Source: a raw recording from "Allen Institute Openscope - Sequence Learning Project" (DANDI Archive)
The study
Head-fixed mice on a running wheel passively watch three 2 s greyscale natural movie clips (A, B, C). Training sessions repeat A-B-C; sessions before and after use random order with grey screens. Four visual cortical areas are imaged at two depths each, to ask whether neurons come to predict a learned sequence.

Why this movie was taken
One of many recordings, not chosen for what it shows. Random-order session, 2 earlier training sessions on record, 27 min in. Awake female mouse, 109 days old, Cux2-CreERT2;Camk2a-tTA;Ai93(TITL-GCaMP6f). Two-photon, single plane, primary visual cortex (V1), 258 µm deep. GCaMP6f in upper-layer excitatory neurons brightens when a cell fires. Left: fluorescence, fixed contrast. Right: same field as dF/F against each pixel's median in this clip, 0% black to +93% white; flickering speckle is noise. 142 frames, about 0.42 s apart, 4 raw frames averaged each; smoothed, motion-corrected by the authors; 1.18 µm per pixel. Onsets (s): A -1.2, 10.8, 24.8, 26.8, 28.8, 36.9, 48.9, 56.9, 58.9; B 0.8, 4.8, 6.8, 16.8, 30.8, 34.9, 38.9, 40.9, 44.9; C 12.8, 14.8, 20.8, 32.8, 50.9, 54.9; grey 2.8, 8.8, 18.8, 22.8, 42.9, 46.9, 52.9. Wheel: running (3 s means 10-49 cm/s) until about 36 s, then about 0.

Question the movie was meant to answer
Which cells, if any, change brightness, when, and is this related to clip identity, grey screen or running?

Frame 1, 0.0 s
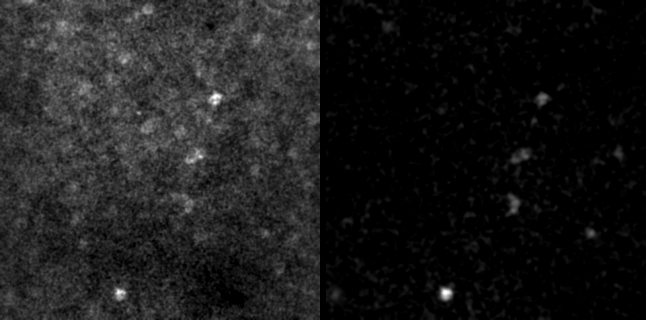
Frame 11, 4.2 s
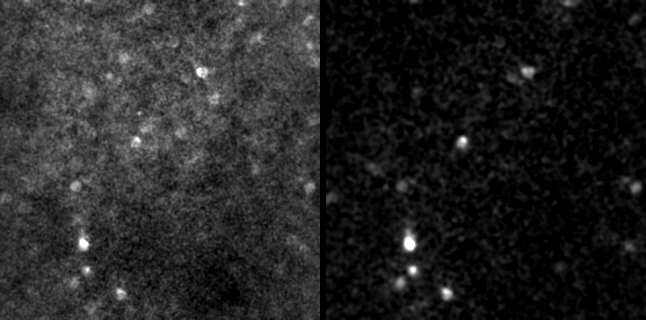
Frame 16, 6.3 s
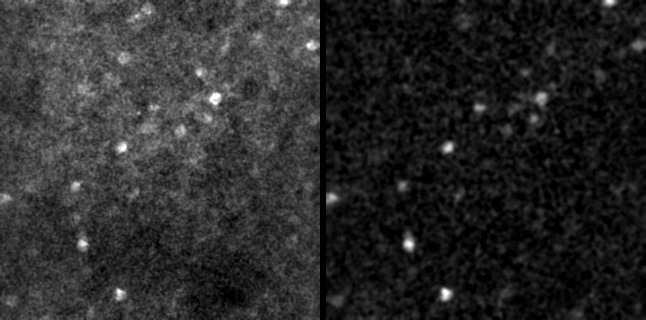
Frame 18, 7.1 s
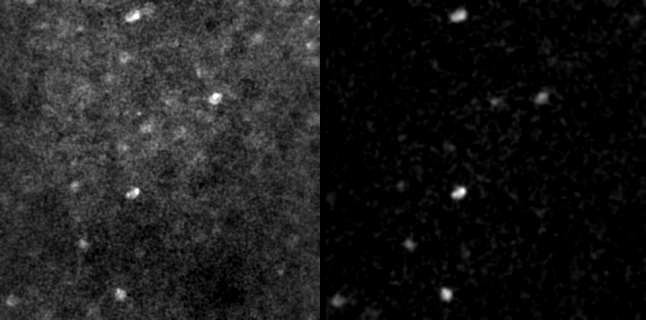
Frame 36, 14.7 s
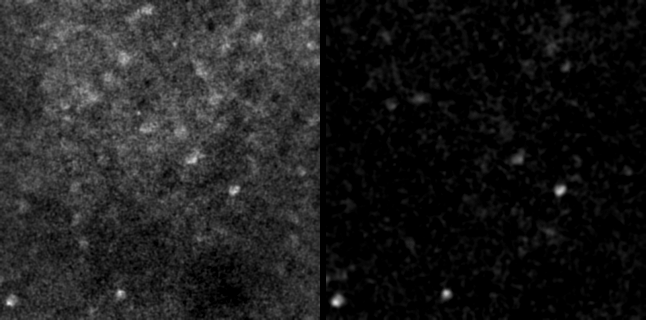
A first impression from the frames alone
The same A-then-B succession of neighbouring neurons appears twice, about 30 s apart. Seen: 1.2 s into the first A (frame 1), an upper central soma site, a lower central soma site and a distant side soma are weakly raised. At 1.5 s into the A at 28.8 s (frame 73), the same three sites appear raised, two of them strongly. In the B that follows each time, at 0.9 s (frame 5) and 1.1 s (frame 77), a close pair flanking the lower central site lights together with the lower neuron that has a process above it. The earlier notes compared this A only with the A just before it, and called the mid-A wave weakly scene-linked; they did not match it to frame 1. Inference: a local relay spanning the trained A-to-B transition may be reproducible. These were the only two B presentations preceded by A during running, so scene tuning and learned sequence context are confounded. The A-to-B at 38.9 s, after running stopped, did not recruit the group.

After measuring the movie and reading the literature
Same neuron sequence seen twice, timed to clips
In one running mouse, nine recorded sites in visual cortex brightened in nearly the same order both times clip A was followed by clip B, 30 s apart, and six of the nine stayed quiet for the rest of the minute; with only two occurrences, the cause (clip order, gaze or arousal) is untested.

The tests that would identify the cause (full session, eye position, pre-training session) cannot be run here. What can be said is that the recurrence itself is real.

In this running mouse, the end of clip A and the following clip B raised many of the same upper-layer V1 sites twice, 30 s apart. Most named sites fall on the same pixels; the upper central one is doubtful. Nine sites recur, of 19 active in the first pass and 25 in the second (3.7 expected), with peak times within 0.26 s and order correlation 0.96. Ten and sixteen sites did not recur. The population match (r=0.46) is the best of 8,001 window pairs and peaks at the exact stimulus interval; without the nine it is 0.22. Motion and repeated frames do not explain it. Averaging four raw frames and smoothing blur time and may merge neighbours, but cannot make two separated episodes agree.

Strict scene tuning fails. Cells chosen from one pass only respond in the other pass, 3 of 7 or 3 of 10 in late A and 6 of 14 or 6 of 13 in B, and less in the other three running As (0-1 active) and Bs (1-4 active). For B this is a difference of degree. Six of the nine stay quiet for the rest of the minute; three do not.

Whether the preceding clip is the cause is open. For it: both running A-to-B cases match, and other running Bs share a largely different set (B at 4.8 and 16.8 s share seven sites). Against it: there are two cases, this pair would be the best of ten B pairs by chance one time in ten, and selectivity is already present in late A, before a randomly chosen B, though on only three recurring sites. Clip C recurs equally strongly after different predecessors (order 0.90 over seven sites), yet the C that followed B shares none.

I favour scene responses gated by a shared unmeasured state or gaze (about 50%). Clustering (p=0.006) fits similar gaze, but this is inference. Predecessor context gets about 28% (learned 8%). A local relay is not supported: timing is unrelated to distance.

The same field in two other sessions is near baseline during A-to-B at rest, which does not decide, as the group is also silent at rest here. The record reports no such result. The nearest opened paper, PMC8397750, describes clip-timed, gain-variable episodes in mouse V1; this is one more instance of that kind, with the A-to-B boundary as the only new feature.

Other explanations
1. B response depends on A having preceded it (plain stimulus history/adaptation, or learned A-B): about 28%, learned about 8%. For: 2 of 2 running A-to-B match, 0 of 3 other running Bs match them as well (r 0.00-0.25 vs 0.48). Against: n=2; with five running Bs, the A-preceded pair is the best of 10 pairs by chance 1 in 10; late-A cells are selective too; in the main movie the third A-preceded B (at rest) does not match (-0.09, -0.08). Tests needed and not runnable here: many B-after-A vs B-after-other showings, matched running, pre-training.
2. Fixed scene tuning with independent trial failures: about 14%. For: clip timing. Against: joint absence in most other showings. The strict version (equal firing in every B) is contradicted.
3. Intrinsic self-propagating local relay: about 7%. For: order, clustering. Against: clip timing; peak-time difference unrelated to distance (rho -0.10, p 0.57); 0.42 s frames cannot resolve it.
4. Artefact or mismatched cells: about 1%, except the doubtful upper site. Each frame averages four raw frames and is smoothed; that blurs timing to about 0.4 s and can merge adjacent cells, but it treats all times alike and cannot create a match between episodes 30 s apart. The dF/F panel was not used for these statistics. The one-minute excerpt can make cells look more exclusive than they are.

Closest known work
Nearest: PMC8397750 (opened, passages): mouse V1 L2/3 natural-movie responses are sparse episodes, stable in time, variable in gain. Same: clip-timed, variably expressed episodes. Left as new: only this particular pair of ordered recurrences across an A-to-B boundary in a random-order session.
PMC9481246 (opened, passages): similarity of responses to movie repeats depends on behavioural state. Differs: Neuropixels, no clip order.
PMC7018721 (opened, passages): small sets of V1 neurons represent images while patterns vary by trial; gaze controlled; patterns similar in running and rest, which speaks against a strong running effect. Differs: flashed images.
PMC10849505 (opened, passages): two-photon L2/3 V1 after ABCD grating training, cells selected by sequence context. Differs: gratings, 250 ms elements.
PMC10212951 (opened, passages): stimulus-specific rank order of responses in monkey visual cortex; faster timescale.
PMC2785877 (opened, passages): cat V1 responses carry preceding-stimulus information; several hundred ms.
Openings only: PMC8397766, PMC8376248.

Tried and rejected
Motion, repeated frames, saturation. Slow cells driving the match: B-B stays 0.52 without six of them. Chance alignment. Propagation by distance: none. Pooled predecessor effect, same clip, same vs different predecessor: main 0.069/0.039; rec_16014647 0.090/0.053; rec_16014663 0.032/0.032; rec_16015178 0.219/0.205; rec_16015270 0.050/0.004; small and not tested for significance. My earlier statement that the whole group is confined to the two episodes is withdrawn: 3 of 9 sites fire elsewhere.

